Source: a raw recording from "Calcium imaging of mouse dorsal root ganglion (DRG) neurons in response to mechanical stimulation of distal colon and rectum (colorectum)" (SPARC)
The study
The authors keep DRGs (T12 to S1) connected to the colorectum ex vivo, in warm Krebs solution, and image sensory neurons while the colorectum is distended, sheared by fluid flow or exposed to chemicals, to characterise the afferents and locate them among the ganglia.

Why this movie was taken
It is one of many recordings made to survey which neurons respond to each stimulus. This is the T13 ganglion of a male mouse, 13.5 weeks, saline group. The file name indicates mucosal shear (fluid flow along the colorectal lining); 'lyr3' probably means a third focal layer. VGLUT2 neurons express GCaMP6f, brighter when calcium rises. Only a small share of a ganglion's neurons serve the colon. Top: widefield fluorescence, reduced in size. Bottom: same field, aligned, showing each spot's rise over baseline relative to its surroundings (black none, white 4%), lightly smoothed; it hides field-wide changes, and focus shifts, movement, debris or dust can light it up. 180 of 1800 frames kept, 0 to 29.8 s, so brief events may be missed. Stimulus onset and scale are not recorded. Nobody chose this recording for its content; it may be uneventful.

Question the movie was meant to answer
Do any neurons in this ganglion change their calcium signal during the mucosal shear recording, and if so where and when?

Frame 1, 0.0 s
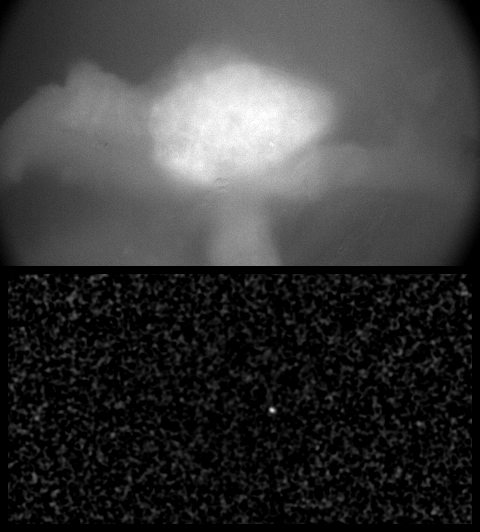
The T13 dorsal root ganglion houses the cell bodies of sensory neurons, each sending one axon branch to the periphery and another to the spinal cord. A few of them innervate the colorectum, where fluid flow over the lining can deform their endings, open mechanically gated channels and trigger action potentials. From other work on DRG neurons, spikes reaching the soma open voltage-gated calcium channels. GCaMP6f in the VGLUT2 neurons should then brighten within a fraction of a second and fade over roughly a second as calcium is cleared. The recording asks which somata, if any, do this during shear.

The ganglion is now mostly quiet relative to its baseline. Its densely packed somata glow together from resting GCaMP6f and tissue autofluorescence, while the dimmer nerve and root trunks leave it on several sides, and the change map shows only noise over nearly all of it. One compact spot near the ganglion's lower edge is the exception, matching a bright point in the raw image. It is probably a neuron whose calcium is already raised, by ongoing firing or an earlier stimulus, but bright debris that has shifted slightly could look the same. A later decay would favour a neuron; with stimulus onset unrecorded, shear cannot yet be credited.

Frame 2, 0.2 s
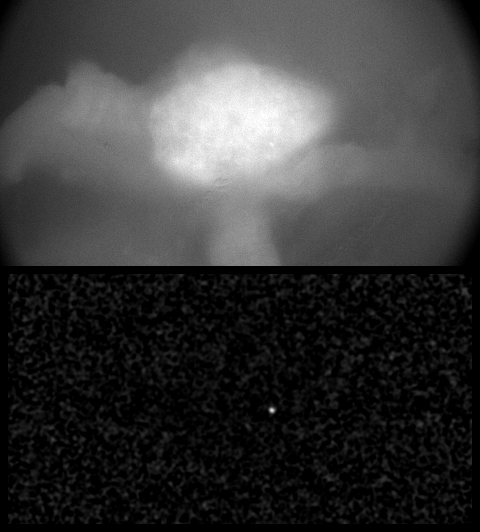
The ganglion did not visibly change its activity over these 0.2 s. The candidate neuron near the lower edge still stands above its baseline at about the same strength and in the same place. No other soma has joined it, and the fainter speckle elsewhere is only lower noise, not neurons falling silent.

A steady signal over so short an interval does not identify the source. GCaMP6f fades over roughly a second even after a short burst, so a neuron that had just stopped firing would have lost only a little of its signal by now, and one still firing would hold its calcium up. Shifted debris would also look constant. The signal staying in one place does argue against a one-frame noise flash. The next few seconds should tell more, because calcium clearance would dim a neuron that has stopped firing.

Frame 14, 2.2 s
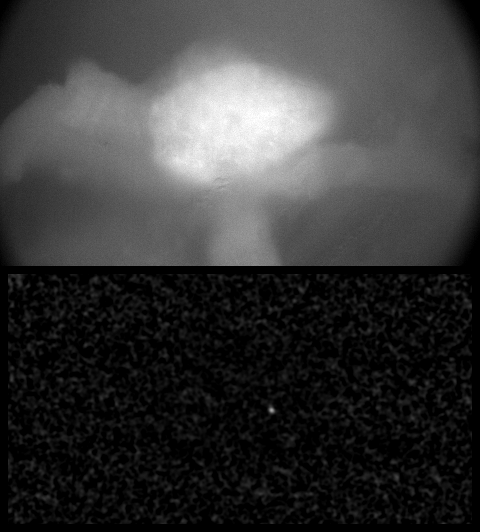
The candidate neuron near the ganglion's lower edge is probably clearing calcium after a bout of firing. Its GCaMP6f signal edges up to about 0.7 s, falls to roughly a third of that by 1.8 s, then recovers sharply at 2.2 s. The matching bright point in the raw image dims and returns with it. The fall has a time constant near 1.2 s, as expected when spikes stop or slow while pumps and exchangers remove calcium from the soma and the sensor releases it; in DRG somata of this kind, GCaMP6f usually returns to baseline within 1-2 s (PMC6513768).

The rebound could be a new spike or short burst adding calcium before clearance was complete, but so far it rests on one frame and later frames must confirm it. The decay favours a neuron over fixed debris, and a small bright speck elsewhere in the ganglion stays constant, so a general focus change is unlikely. No other soma has joined, so any activity is confined to one cell, and spontaneous firing explains it as well as shear does.

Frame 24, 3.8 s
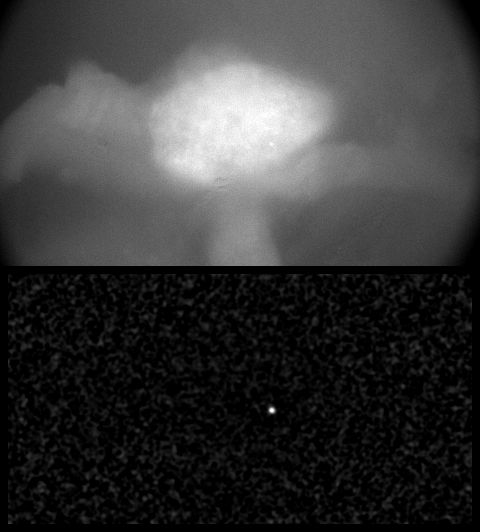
The candidate neuron has probably fired again, more strongly than at 2.2 s. Its GCaMP6f signal peaks at 2.3 s, slips until about 2.8 s, then climbs steeply to its highest value so far, roughly 10-12% above baseline, at 3.3 s, and has lost about a third of that by 3.8 s. A rise over half a second fits a short burst of spikes, each adding calcium faster than the soma can clear it. The 2.2 s rebound lasted into the next frames, so it was not single-frame noise and was probably a smaller burst.

A second rise in exactly the same place makes a drifting particle less likely. The whole ganglion shifts very slightly between 1.8 and 3.7 s, but the signal rises, dips and rises again within that time, so the shift does not explain it. No other soma has joined. The pattern suggests one afferent firing intermittently, either spontaneously or during ongoing shear; without stimulus timing these cannot be separated.

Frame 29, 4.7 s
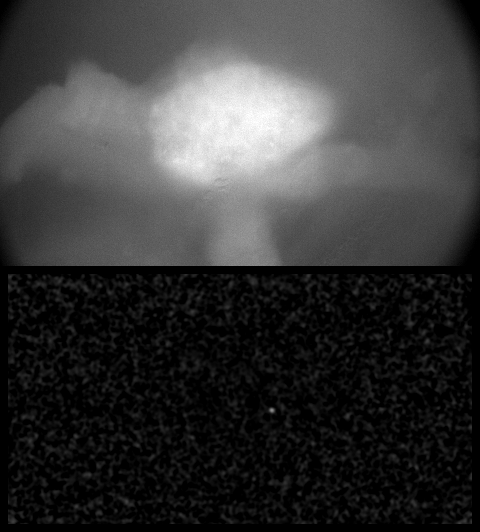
The candidate neuron is clearing calcium again, and its strong burst probably ended soon after the 3.3 s peak. Its GCaMP6f signal falls smoothly from then, steeply at first and more slowly later, with a time constant near 1.3 s, yet at 4.7 s it is still clearly above the noise. The bright point in the raw image fades back into the ganglion's glow over the same time. A fall that slows as it proceeds is what clearance would produce, since pumps and exchangers remove less calcium as its level drops. Occasional further spikes could also be holding up the tail.

A second fall over about a second, after a rise lasting a few tenths, strengthens the case for a firing neuron: focus or tissue movement would have to mimic that time course twice at one spot. The signal has not reached baseline, so another burst would add to leftover calcium. No other soma has responded, and shear still cannot be told from spontaneous firing.

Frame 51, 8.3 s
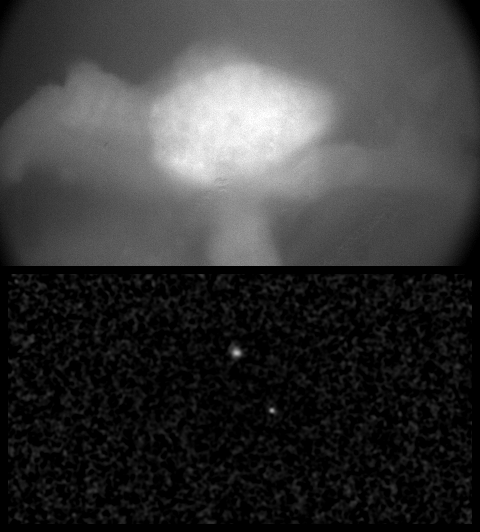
A second neuron has probably begun firing, this one in the upper middle of the ganglion. Its GCaMP6f signal is barely above noise at 5.8 s, clear by 6.5 s and still climbing to 8.3 s. A rise over about 2.5 s without decay suggests sustained spiking, with calcium entering faster than the soma clears it; a single short burst would already be fading. Onset of shear could recruit an afferent this way, but spontaneous firing could too.

The first candidate drops nearly to noise by about 5.6 s and then fires at least three more times, its signal jumping at 5.8, 6.5 and 8.0 s and decaying over about a second in between. The two largest jumps add about 4% within 0.2 s, the size and speed that single spikes or brief bursts give in colorectal DRG somata (PMC6513768). Abrupt rises, slower decays and a fixed position fit spiking far better than a moving particle, and a movement or focus shift could not dim this cell while its neighbour brightens. The site is narrower than the new signal, so it is probably a small neuron, or one in sharper focus.

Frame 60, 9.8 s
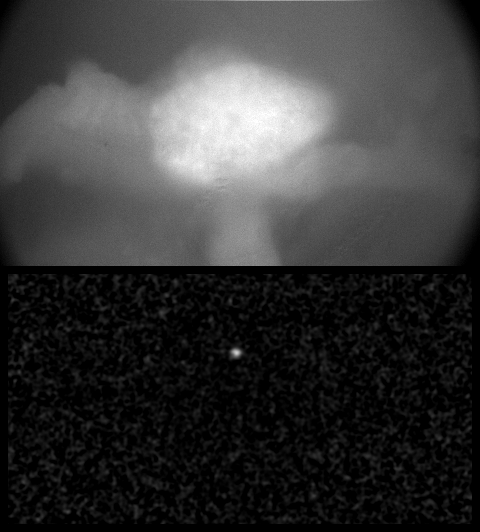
The upper-middle neuron is probably still firing, with calcium entry and clearance now nearly balanced. Its GCaMP6f signal climbs little and holds close to its 8.3 s level through 9.8 s, in the same place. A soma that had fallen silent at 8.3 s would probably have dimmed visibly by now, so repeated spiking is the simplest reading. Slow calcium release from mitochondria, which help handle large calcium loads in DRG neurons (PMC6709205), could also prolong a plateau. The rise is only a few percent partly because widefield light from neighbouring somata dilutes it.

The lower neuron fades over about a second and is close to the noise by 9.8 s, as clearance after a small burst would predict. Its fall beside a steady neighbour again argues against a shared focus shift. Its bursts have come at uneven intervals of about 0.7 to 2.5 s, so regular perfusion pulsing is unlikely to drive them. No third soma has joined.

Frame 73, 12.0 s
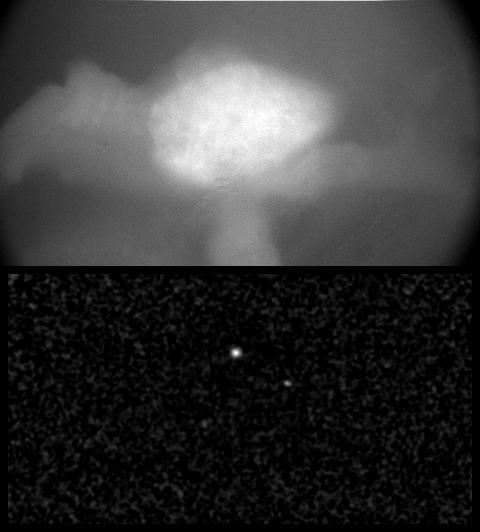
The upper-middle neuron is probably still firing, and its spike rate may have just increased. Its GCaMP6f signal holds roughly level to 11.3 s, then strengthens through 11.7 s to its brightest so far at 12.0 s. Mitochondrial release could prolong a plateau, but a fresh rise is better explained by new calcium entry through voltage-gated channels. Activity lasting more than 5 s suits a slowly adapting afferent under continued stimulation, though a spontaneously active cell could do the same.

A third neuron is probably joining in the right-hand part of the ganglion. It first gives a small transient near 10.3 s that fades within about a second, perhaps a spike or two. Its signal then jumps by about 3.5% between 11.7 and 11.8 s and stays up at 12.0 s, as a short burst would make GCaMP6f do. A fainter spot lower in the ganglion, to the left of the first candidate, barely exceeds noise and cannot be called activity. The last remnant of the first candidate's signal fades by about 10.5 s, so the active cells are changing over one by one.

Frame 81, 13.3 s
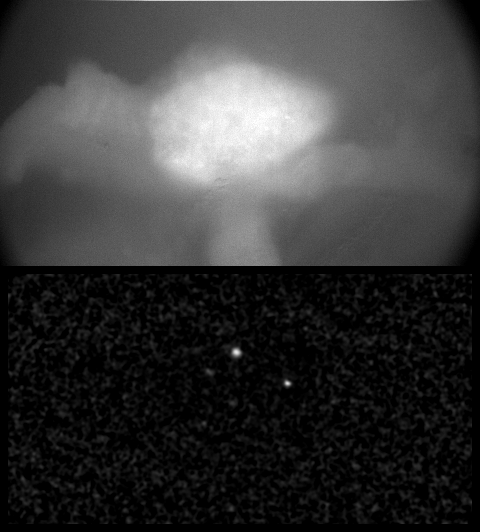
The third neuron, in the right-hand part of the ganglion, is probably firing repeatedly. Its GCaMP6f signal steps up again near 12.5 and 13.0 s and stays high to 13.3 s in the same place, as successive spikes or short bursts would do when each arrives before the last calcium is cleared. A small constant bright speck lies beside it and neither moves nor brightens, which argues against a local shift.

The faint spot lower in the ganglion rises clearly above noise, peaks near 12.5 s and is almost gone by 13.2 s, as calcium clearance after a few spikes might produce. The upper-middle neuron stays active but slips slightly from its peak near 12 s, perhaps because its spike rate has eased. These different time courses argue against one common tissue or focus shift. Recruitment of several cells within seconds could reflect shear, but coincident spontaneous firing remains possible. A weak spot beside the upper-middle neuron is just emerging from the noise at 13.3 s and needs confirmation.

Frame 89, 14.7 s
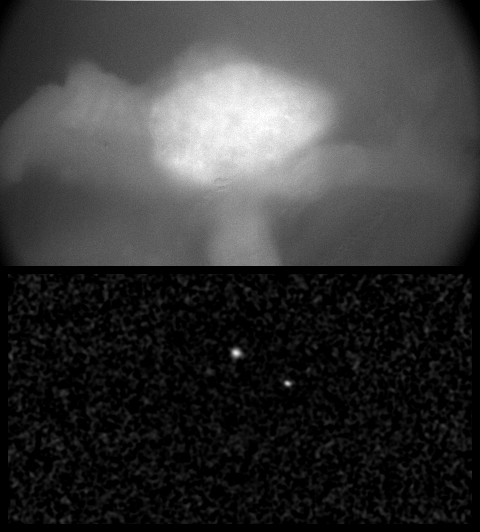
The upper-middle and right-hand neurons are probably both still firing, with calcium entry roughly balancing clearance. The upper-middle GCaMP6f signal holds nearly level through 14.7 s, more than 8 s after it appeared, so maintained spiking remains the simplest reading, although slow mitochondrial release could help sustain it. The right-hand signal peaks near 13.8 s, stays high to about 14.2 s and is weaker at 14.7 s. Its spike rate may be easing, but the drop is too small to show that firing has stopped. This signal is also narrower than the upper-middle one, which suits a small soma or one in sharper focus.

The weak spot beside the upper-middle neuron recurs in the same place through about 14.2 s, then sinks close to the noise. It could be a deeper, blurred soma clearing calcium after a few spikes. The first candidate near the lower edge remains quiet, so any drive from shear is not shared by all these cells.

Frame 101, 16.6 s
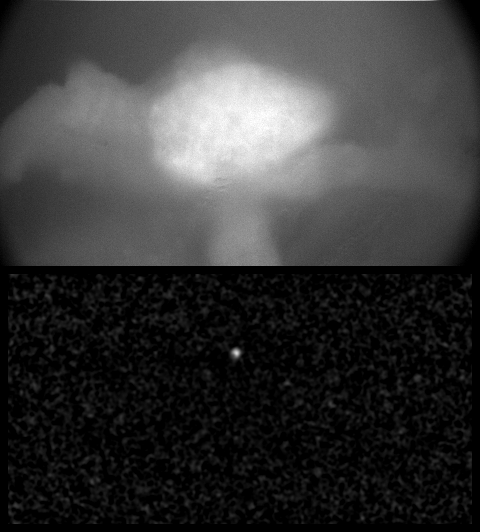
The right-hand neuron has probably stopped firing, or nearly so, and is clearing the calcium left in its soma. Its GCaMP6f signal fades from 14.7 s, is down to less than half its peak by 15.6 s and is only just above the noise at 16.6 s, about 5 s after it rose. This fall after a stepwise rise is the course expected of a spiking neuron. With a time constant near 1.8 s, it is slower than the first candidate's decays of about 1.1-1.3 s, so spikes may have thinned out rather than ended abruptly.

The upper-middle neuron dims slightly by about 15.6 s but then holds, about 10 s after it appeared. It is probably still spiking at a somewhat lower rate. Such different durations could mean that one afferent adapts faster than the other to the same shear, or that they fire independently.

The weak neighbouring spot returns at 15.6-16.0 s, then fades again. Its recurrence at one place hints at sparse firing in a deeper soma, but it remains barely above noise.

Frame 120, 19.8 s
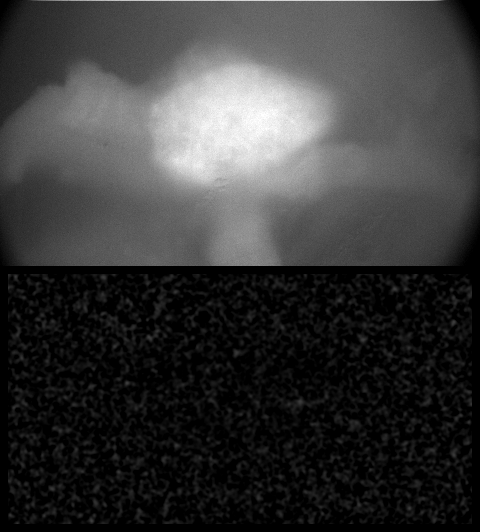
The upper-middle neuron has probably wound down its firing and is clearing calcium from its soma, ending about 14 s of activity. Its GCaMP6f signal slips slightly by 17.1 s, falls progressively from 17.6 s and is barely above noise at 19.8 s. A decline over some 3 s is slower than the sensor's own decay, so spikes probably thinned out before stopping. Mitochondria releasing calcium taken up during long firing could also stretch the tail. The fall in place, without displacement, favours a neuron over shifted tissue. Adaptation to continuing shear, the end of shear flow or a spontaneous stop would all look like this.

Another neuron is probably weakly active in the right-hand part of the ganglion. Its broad, faint signal emerges by about 17.5 s and is still present at 19.8 s. It lies a few signal widths from the earlier right-hand neuron, whose own last trace is gone by about 18 s, so it is a different cell, probably deeper and blurred. In other recordings of this ganglion a source at the matching place also rises and falls, which supports a real soma. A fainter spot lower in the ganglion flickers above noise near 19.2 s. The first candidate stays quiet.

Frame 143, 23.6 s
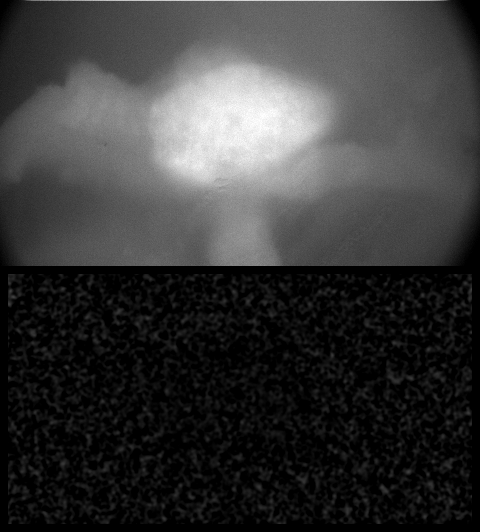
The ganglion has probably returned close to its quiet resting state, with the active neurons firing too little to keep their calcium measurably raised. The upper-middle neuron's GCaMP6f signal shrinks to a tail of about a tenth of its peak by 20.5 s and vanishes by about 22.5 s, so its clearance looks complete and its long bout over. The weak, deeper right-hand cell peaks again near 20.8 s, weakens through 21.6 s and is gone by 22.3 s; a few late spikes followed by calcium clearance would fit. The faint spot lower in the ganglion returns at 20.5 s, where it flickered about a second earlier, and lingers near the noise to about 23 s. Its recurrence hints at sparse firing in another soma.

The first candidate gives one small transient near 21.7 s, about 2% and over within a second, perhaps a single spike, and is otherwise silent. Loss of activity at all sites within a few seconds could mean that shear flow stopped or that the afferents adapted, but their bouts ended at different times, so independent spontaneous firing fits as well.

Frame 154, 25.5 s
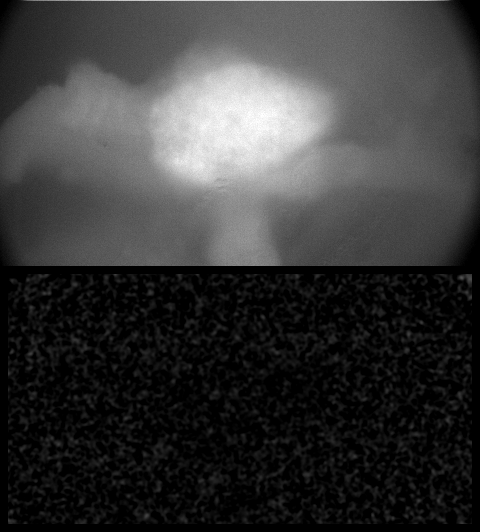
The ganglion did not visibly change and stays at rest from 23.6 to 25.5 s. None of the earlier active sites rises above noise in the change map, and the few brighter specks last a single frame or lie outside the ganglion.

The upper-middle neuron has now been at baseline for about 3 s, longer than GCaMP6f needs to fade, so it is probably firing little or not at all. The candidate near the lower edge burst at intervals of about 0.7 to 2.5 s early on but has given only one small transient in the 17 s since. Such a gap suggests that its drive has gone or its excitability has dropped, although an irregular spontaneous firer could also pause this long. Isolated spikes could still go unseen beneath the noise, and a neuron firing steadily throughout would be absorbed into its own baseline. The silence therefore fits shear having ended, adaptation or a spontaneous lull.

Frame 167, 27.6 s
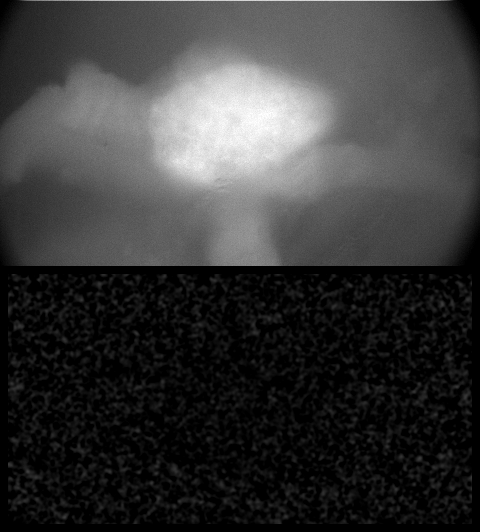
The ganglion did not visibly change and remains at rest from 25.5 to 27.6 s. The change map holds only noise over it, and no speck persists at an earlier active site or elsewhere as a GCaMP6f transient lasting about a second would.

All the candidate neurons have now been quiet together for about 4 s, whereas at least one was active for most of the first 22 s. A common drive such as shear flow having ended, or the afferents having adapted to it, would leave the ganglion like this. The main bouts ended one after another, however, between about 10 and 22 s rather than together, so the silence alone does not favour a shared cause over a chance lull among spontaneous firers. No cell fires a fresh burst that could mark a change in flow. Sparse single spikes could still be hidden, because widefield glow from neighbouring somata dilutes the small calcium rise each one produces.

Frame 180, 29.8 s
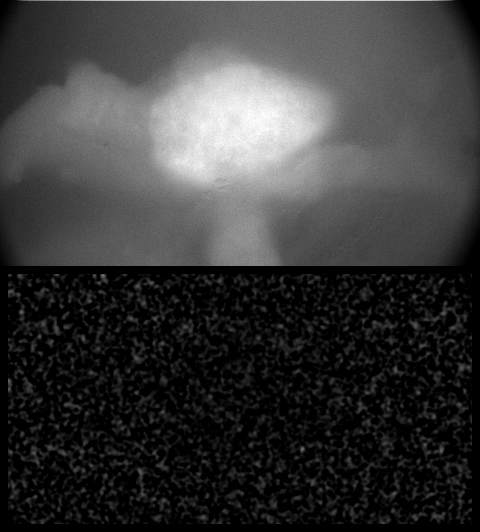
The ganglion did not visibly change and ends the recording at rest. The speckle strengthens at 29.8 s, but it does so equally over the ganglion and the empty bath, so it is noise, probably because fewer frames are averaged at the end of the recording, and not a wave of firing. No soma-like spot rises at any earlier active site.

The candidate neurons have now been quiet together for over 6 s, enough for GCaMP6f and most residual calcium to have returned to baseline. Over the whole recording, three neurons are well supported: one near the lower edge that burst repeatedly in the first 8 s, one in the upper middle active from about 6 to 20 s, and one on the right active from 11.8 s and faded by about 17 s. Their rises differ: the lower and right-hand cells step up abruptly, as after spikes or brief bursts, while the upper-middle cell swells smoothly. The long bout would suit a slowly adapting afferent, but without stimulus timing or a repeat, neither a shear response nor a colonic target can be assigned.

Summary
DRG somata report what their distant sensory endings are doing. Spikes reaching the soma open voltage-gated calcium channels, GCaMP6f brightens, and clearance dims it again. Most of this ganglion's neurons showed no detectable change from baseline for 30 s, while a few changed one after another. A small neuron near the lower edge was raised at 0 s and burst repeatedly, with jumps near 0.5, 2.2, 3.0-3.3, 5.8, 6.5 and 8.0 s, each followed by decay over about a second; it then fell silent apart from one small transient near 21.7 s. A broader signal in the upper middle emerged at about 6 s, was strongest from about 12 to 15 s and had almost gone by 20.5 s, probably a neuron firing for a long period. A narrower right-hand neuron gave a small transient near 10.3 s, stepped up at 11.8 s, held to about 14 s and had faded nearly to noise by 16.6 s. A weaker, blurred cell on the right was active from about 17.5 to 22 s, and faint brief signals appeared beside the upper-middle neuron (13-16 s) and at two places lower in the ganglion (12.5 s; 19-23 s). The ganglion then stayed quiet to the end.

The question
Answered for where and when, not for why. Three neurons very probably raised their calcium: one near the lower edge (0 to about 9 s, in bursts), one in the upper middle (about 6 to 20 s) and one on the right (11.8 to about 17 s). A fourth, weaker cell on the right probably did so from 17.5 to 22 s. The lower cell shows at 0.0 and 3.8 s; the 13.3 s frame shows the upper-middle and right-hand cells, and 19.8 s the end of the upper-middle cell's decay. A bright speck beside the right-hand neuron stayed constant throughout, so movement does not explain these changes. In another recording of this ganglion at apparently the same focus, probably during graded distension, the three main cells were silent while the fourth and other cells were active. Firing during shear but not distension is how this group defines mucosal afferents (PMC6513768), but one recording of each, with unrecorded stimulus timing, cannot exclude spontaneous firing or show that these cells serve the colorectum. A rise shared by the whole field, or steady firing throughout, would be missed.

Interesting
1. The upper-middle neuron's calcium swelled over some 6 s without visible steps, stayed high, then took about 3 s to decline, whereas the other two main cells stepped up by 3-4% within 0.2 s. In colorectal DRG somata, GCaMP6f stops resolving single spikes above about 4 Hz (PMC6513768), so it could be a slowly adapting afferent firing faster; a soma out of focus, or mitochondria handling a large calcium load (PMC6709205), could also smooth the signal. The time course is well supported, its cause is not. Recording its spikes during timed shear, then repeating with mitochondrial calcium uptake blocked, would separate these.

2. The three main neurons were active in turn, with bouts lasting about 9, 14 and 5 s. The afferents could differ in threshold or adaptation, flow could reach their endings at different times, or they could fire independently. The order is clear, its meaning a guess. Repeated flow steps and no-flow controls, with the colonic endings traced, would test it.

3. The lower-edge neuron burst at irregular intervals of about 0.7 to 2.5 s and then stopped. Its abrupt rises and second-long decays at a fixed place make spiking likely, but whether shear drove it is unknown. Blocking sodium channels with tetrodotoxin plus a Nav1.8 blocker should abolish the bursts, and blocking only the endings in the colon would show whether they start there.

